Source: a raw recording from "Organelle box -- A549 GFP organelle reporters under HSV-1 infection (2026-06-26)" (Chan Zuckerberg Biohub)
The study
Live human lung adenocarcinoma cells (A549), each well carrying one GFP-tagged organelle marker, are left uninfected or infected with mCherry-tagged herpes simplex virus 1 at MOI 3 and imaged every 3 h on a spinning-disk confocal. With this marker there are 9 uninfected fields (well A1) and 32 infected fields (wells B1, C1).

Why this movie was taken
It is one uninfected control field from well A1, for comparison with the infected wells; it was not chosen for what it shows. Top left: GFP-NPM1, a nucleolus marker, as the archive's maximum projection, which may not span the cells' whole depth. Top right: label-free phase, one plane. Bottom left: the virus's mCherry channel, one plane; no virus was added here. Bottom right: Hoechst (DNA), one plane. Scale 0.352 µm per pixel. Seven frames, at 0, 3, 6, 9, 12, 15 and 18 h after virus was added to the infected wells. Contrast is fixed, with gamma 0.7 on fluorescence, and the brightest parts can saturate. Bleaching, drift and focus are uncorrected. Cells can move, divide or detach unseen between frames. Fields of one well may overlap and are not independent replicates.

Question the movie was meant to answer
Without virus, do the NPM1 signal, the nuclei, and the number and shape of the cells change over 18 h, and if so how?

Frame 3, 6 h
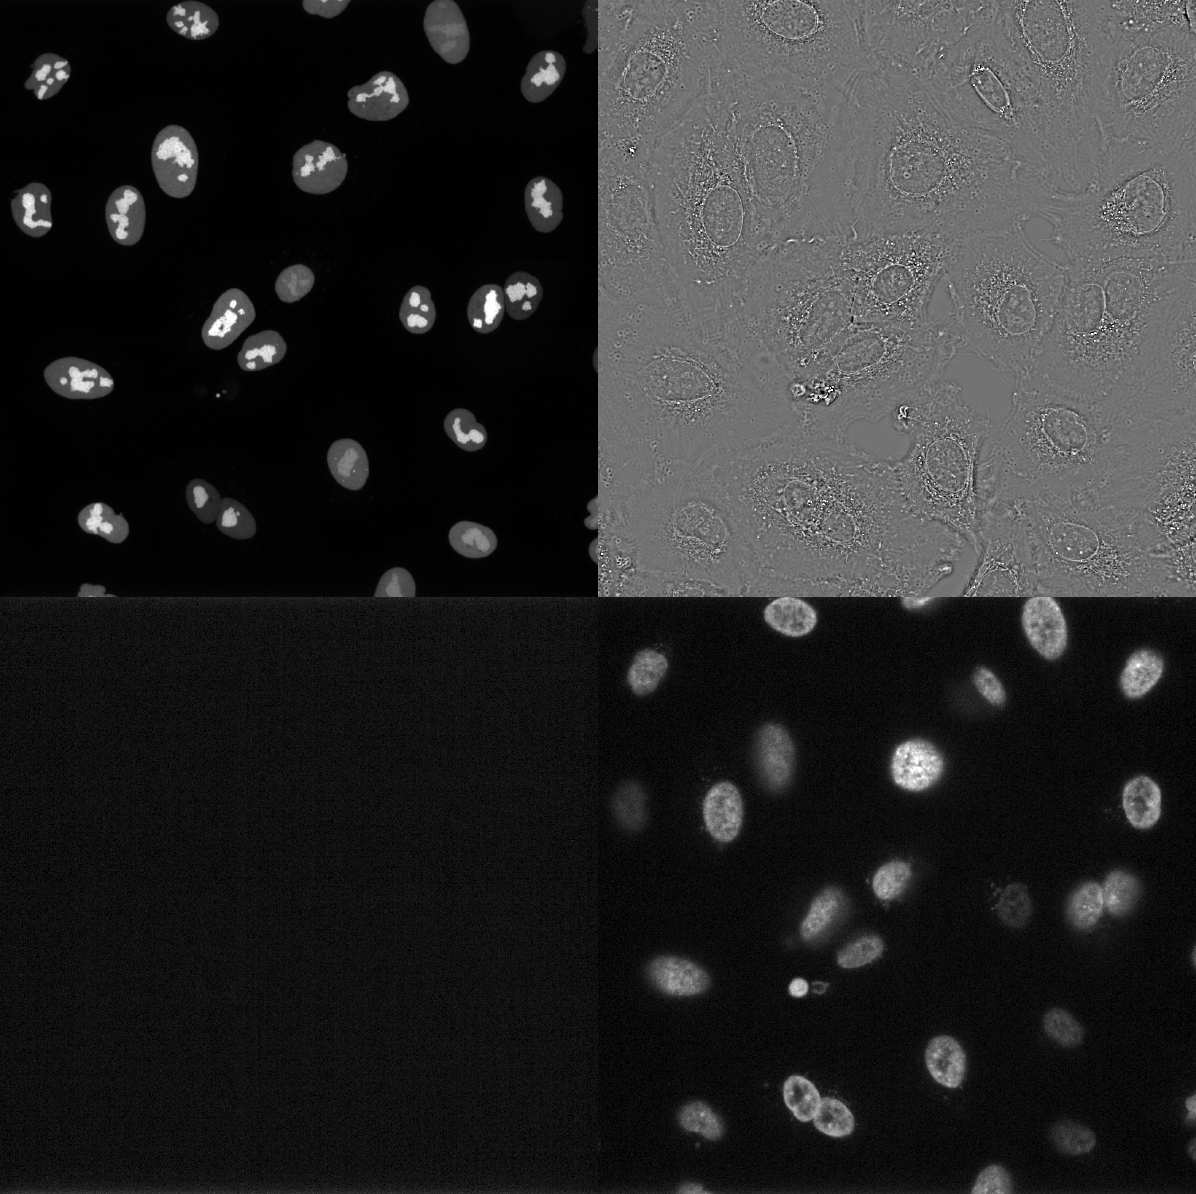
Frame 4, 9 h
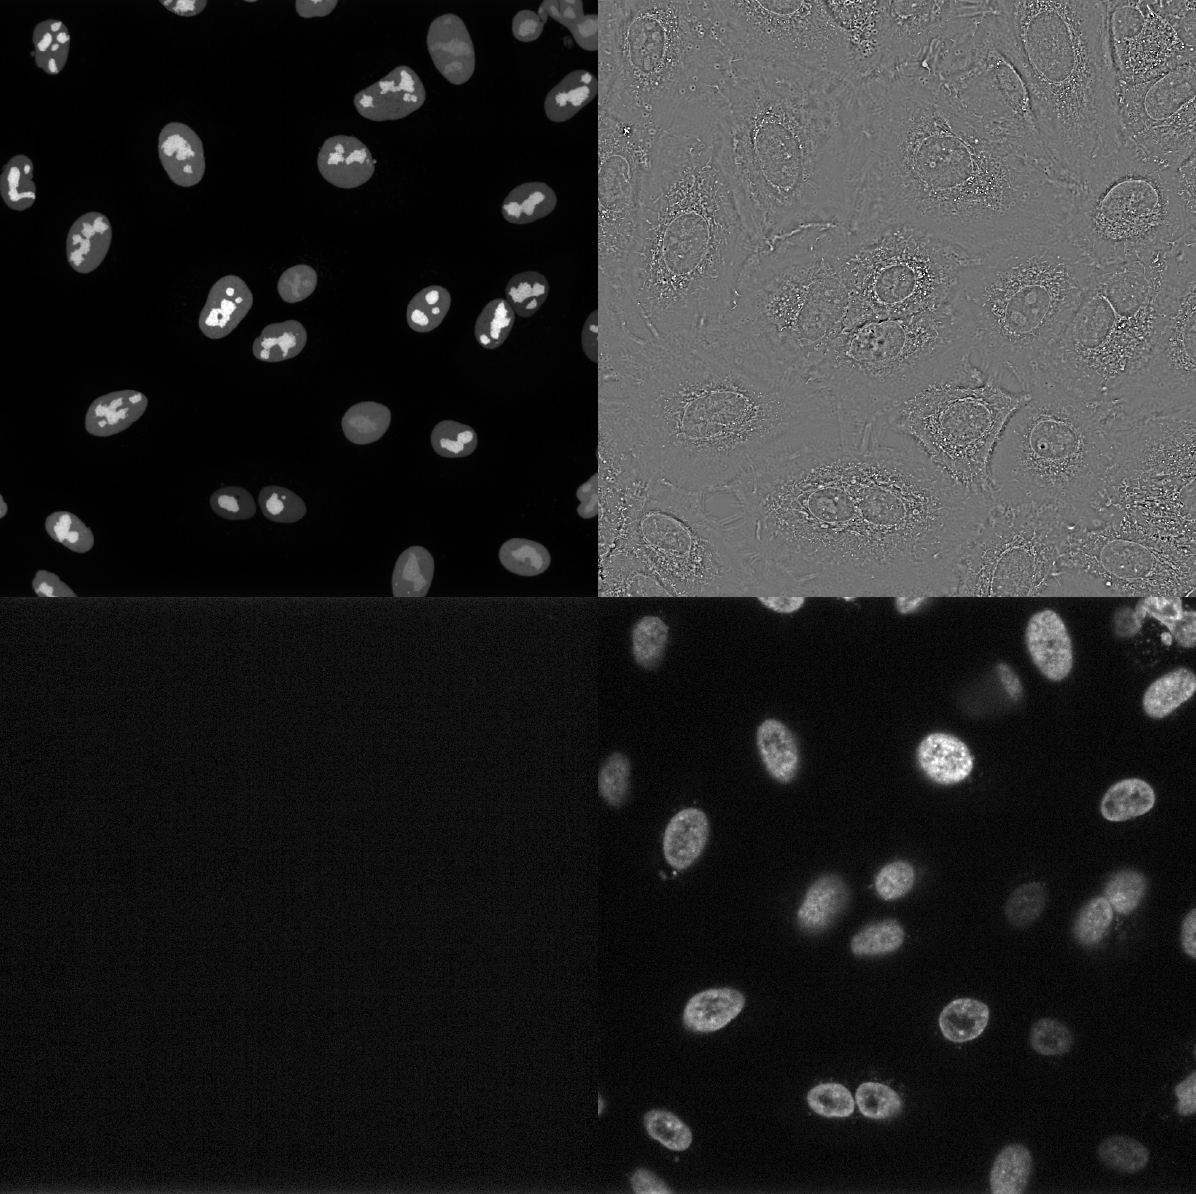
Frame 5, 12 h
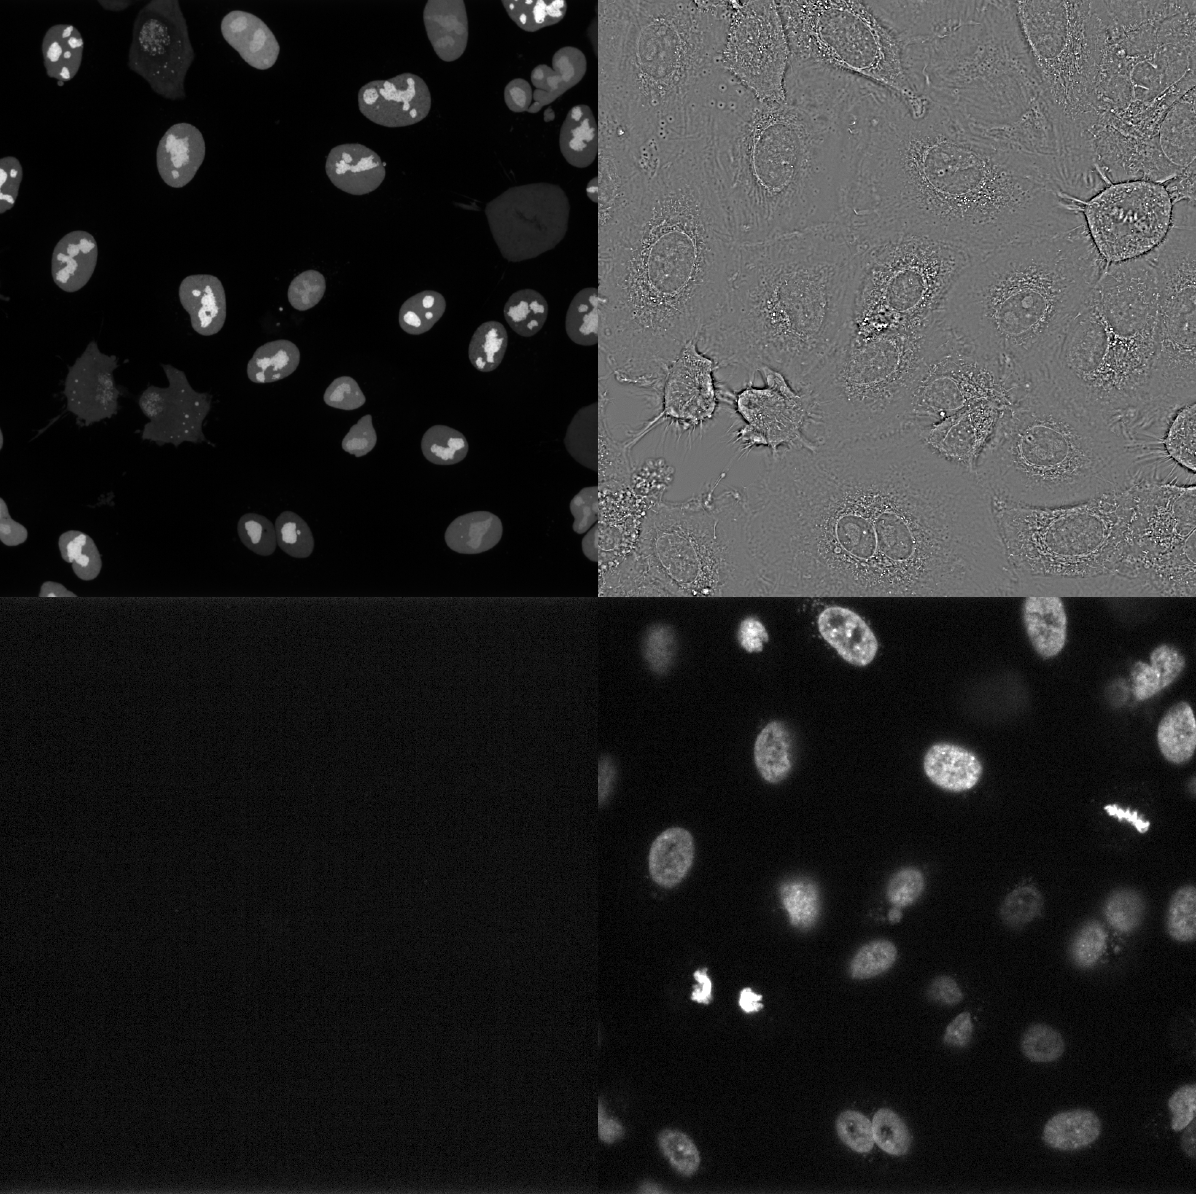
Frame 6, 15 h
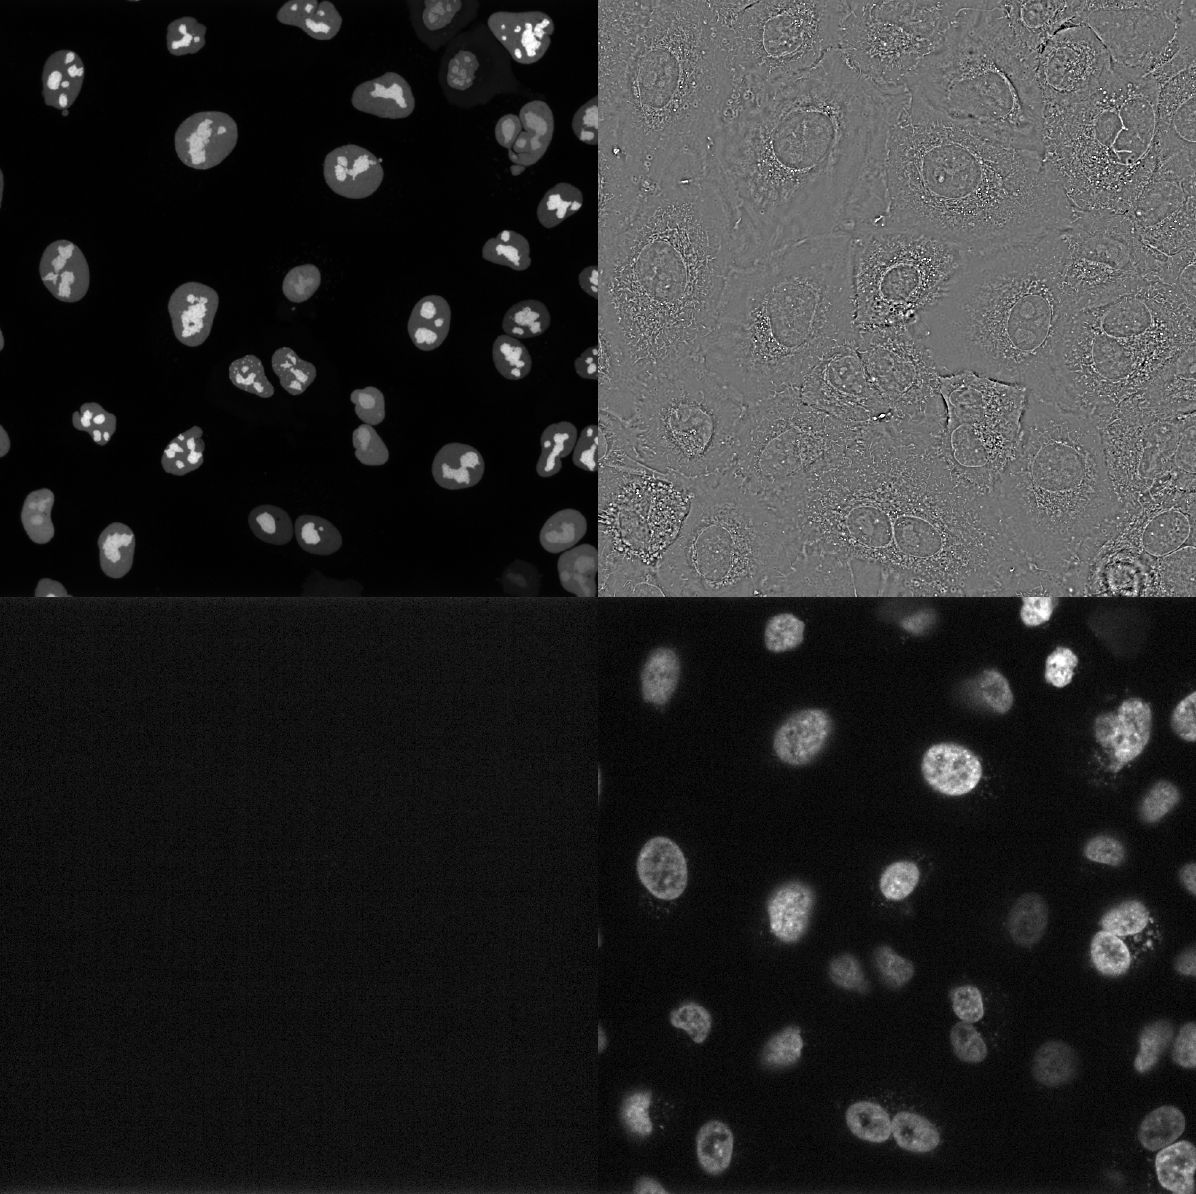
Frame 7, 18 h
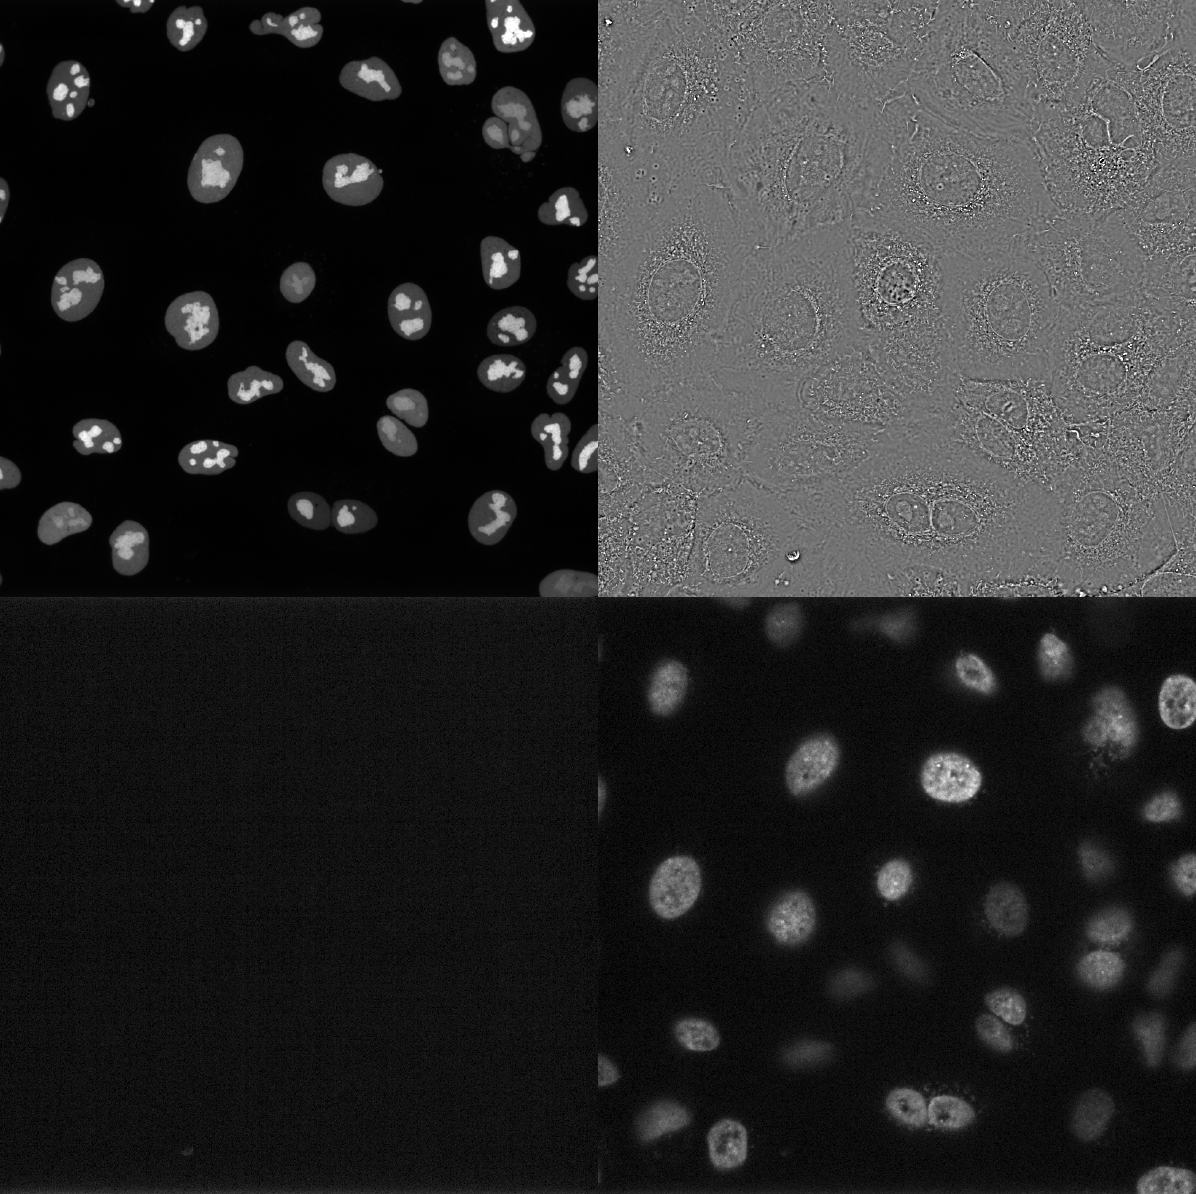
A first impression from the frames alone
Presumed sisters match each other in nucleolar layout while families differ. Seen: at 18 h both central daughters have one connected, elongated or lobed body; both lower-left daughters, which appeared earlier, have several separate rounded bodies; both low-NPM1 daughters have weak, indistinct nucleoli. Established: sister cells share chromosome complement and can inherit similar nuclear organisation, while nucleoli join during G1. Inference: nucleolar layout may be set by something inherited from the mother, such as active rDNA clusters, chromosome arrangement or expression level, rather than by time since division alone. Only three families are visible and parentage is assigned by position.

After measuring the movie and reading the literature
Sister nucleoli look alike here, less so elsewhere
In one movie of uninfected human lung cancer cells, the two daughters of a division rebuilt nucleoli of similar layout, but across four movies the likeness was weaker (18 of 26 sister pairs closer than typical unrelated daughters) and sisters did not have the same number of nucleoli more often than chance.

The likeness does not reach exact nucleolar number: 10 of 26 sister pairs match against 8.1 by chance. It also weakens outside the movie that prompted it. Blinded pairing, 3D data, rDNA or UBF labels and a second well were not available.

When a human cell divides, its nucleoli dissolve and each daughter rebuilds them from pieces that later join. The first reader saw sisters in one uninfected A549 movie end with similar layouts while families differed. In that movie this is real: at 18 h all three named families match broadly (one irregular body each; three and four bodies; one compact low-contrast body each), and an unlisted fourth also matches. Still, the central sisters differed more at 15 h, and the lower-left bodies were already joining.

I assigned 33 families by eye in four uninfected movies of one well. In the second frame after birth, sisters correlated in largest-body share (r=0.52), effective number (0.49) and roughness (0.62). In 18 of 26 pairs the sister was closer than the median same-age non-sister in largest share, but in only 10 of 26 for body count. Largest share survived re-pairing within movie and birth frame with GFP level, contrast and nuclear area removed (p=0.013); body count did not (p=0.13). Age spread within a bin explains little.

Against this, the first frame after birth shows r of only 0.24-0.36. Without the main movie largest share drops to r=0.34 (p=0.046; p=0.08 with the other threshold). A_1_6 gives -0.18, and A_1_7 turns from 0.36 to -0.41 in the third frame. Roughness similarity largely vanishes in high-contrast families, so part of it is inherited GFP-NPM1 level, which suffices for the low-NPM1 family. Many features were tested without correction.

Maximum projection overlaps bodies and lowers counts. Mostly this adds noise, but sisters with the same flatness or tilt could look alike; removing area, solidity and Hoechst level leaves largest share at p=0.043 and effective number at 0.054, so projection is reduced, not excluded. Two-dimensional frames 3 h apart could also hide wrong parentage.

The record has no paper. The nearest opened paper, PMC2658736, found sister nucleolar counts fit random pairing; PMC2475583 found competent NORs split unevenly. My count result agrees. A graded likeness would be the new part.

Seen: sister likeness in the main movie and a modest pooled one. Untested: the cause. Layout set by more than time since division is partly supported for these cells; rDNA clusters or chromosome arrangement remain conjecture.

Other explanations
1. Inherited GFP-NPM1 expression only (contrast r=0.96 between sisters, 0.97 mother-daughter). Enough for the low-NPM1 family and for much of roughness: in high-contrast families roughness falls to r=0.31 (p=0.09, 16 pairs) and 0.05 (p=0.38, 9 pairs). Largest share there is 0.45 (p=0.03), then 0.35 (p=0.12). About 25%.
2. Pairing and selection bias: pairs chosen by me, unblinded, from the same GFP images, at 3 h spacing. Dropping six doubtful or problem pairs leaves r=0.45-0.59 with simple re-pairing (22 pairs); with strict, level-adjusted re-pairing (21 pairs) largest share p=0.025, roughness 0.010, but effective number 0.065 and count 0.088. A bias towards similar-looking partners cannot be excluded. About 15%.
3. Chance plus a striking first movie: main r=0.89-0.98 from 4 pairs; elsewhere weak and mixed. About 10%.
4. Shared age: a uniform 3 h birth-time spread explains under 1% of variance, under 8% with tripled slope. About 5%. Correlated pace of G1 in sisters is not excluded.
5. Projection: see report; could add similarity if sisters share flatness or tilt.

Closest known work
NEAREST: PMC2658736 (opened). HepG2 H4-Dendra2 sisters 4 h after seeding mitotic cells: only 19-24% of pairs had equal nucleolar number against 21.4-22.0% under random pairing; HeLa said to match; over 67% of LEP fibroblast pairs differ. Same: early-G1 sisters against a random-pairing null, and my exact-count result (10 of 26 vs 8.1) agrees. Differs: equality of counts only. What would be new here is a graded likeness (largest-body share, effective number, roughness) with age bin and expression considered.
PMC2475583 (opened): competent (UBF) NORs differ by about one between telophase sisters, slightly closer than random (LEP expected difference 0.90 vs 1.22); rDNA signals equal in 64% of HeLa sisters vs 22% random. Says nucleolar number is not heritable through mitosis, citing Kalmarova 2008, Leung 2004, Smetana 1999.
PMC6879204 (opened): NPM-DsRed nucleoli fuse beyond 3 h after mitosis; no sister comparison in the passages read.
PMC2446407 (opened): NOR-chromosome positions; no sister comparison in the passages read.
PMC2446408 (tried as Kalmarova 2008, HeLa): not in the open collection; known only through citing papers, and it could contain more.
PMC8015717, PMC13726607: seen as search hits only.

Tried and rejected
First segmentation missed dim nuclei; replaced. The new one sometimes collapses very large nuclei to the nucleolus; daughters checked in a montage, mothers re-segmented. Ambiguous or edge births were left out. Touching pairs of unseen birth (2/2, 1/1, 1/2, 1/1, 3/3 bodies) may be binucleate and were not counted. 'Same nucleus later' uses hand slots that may swap sisters. An earlier version of this report leaned on pooled r values and the mixed-age neighbour control; the per-movie split and main-excluded tests weakened it and the probabilities were lowered. Infected movies were not opened, because infection would add a second cause.

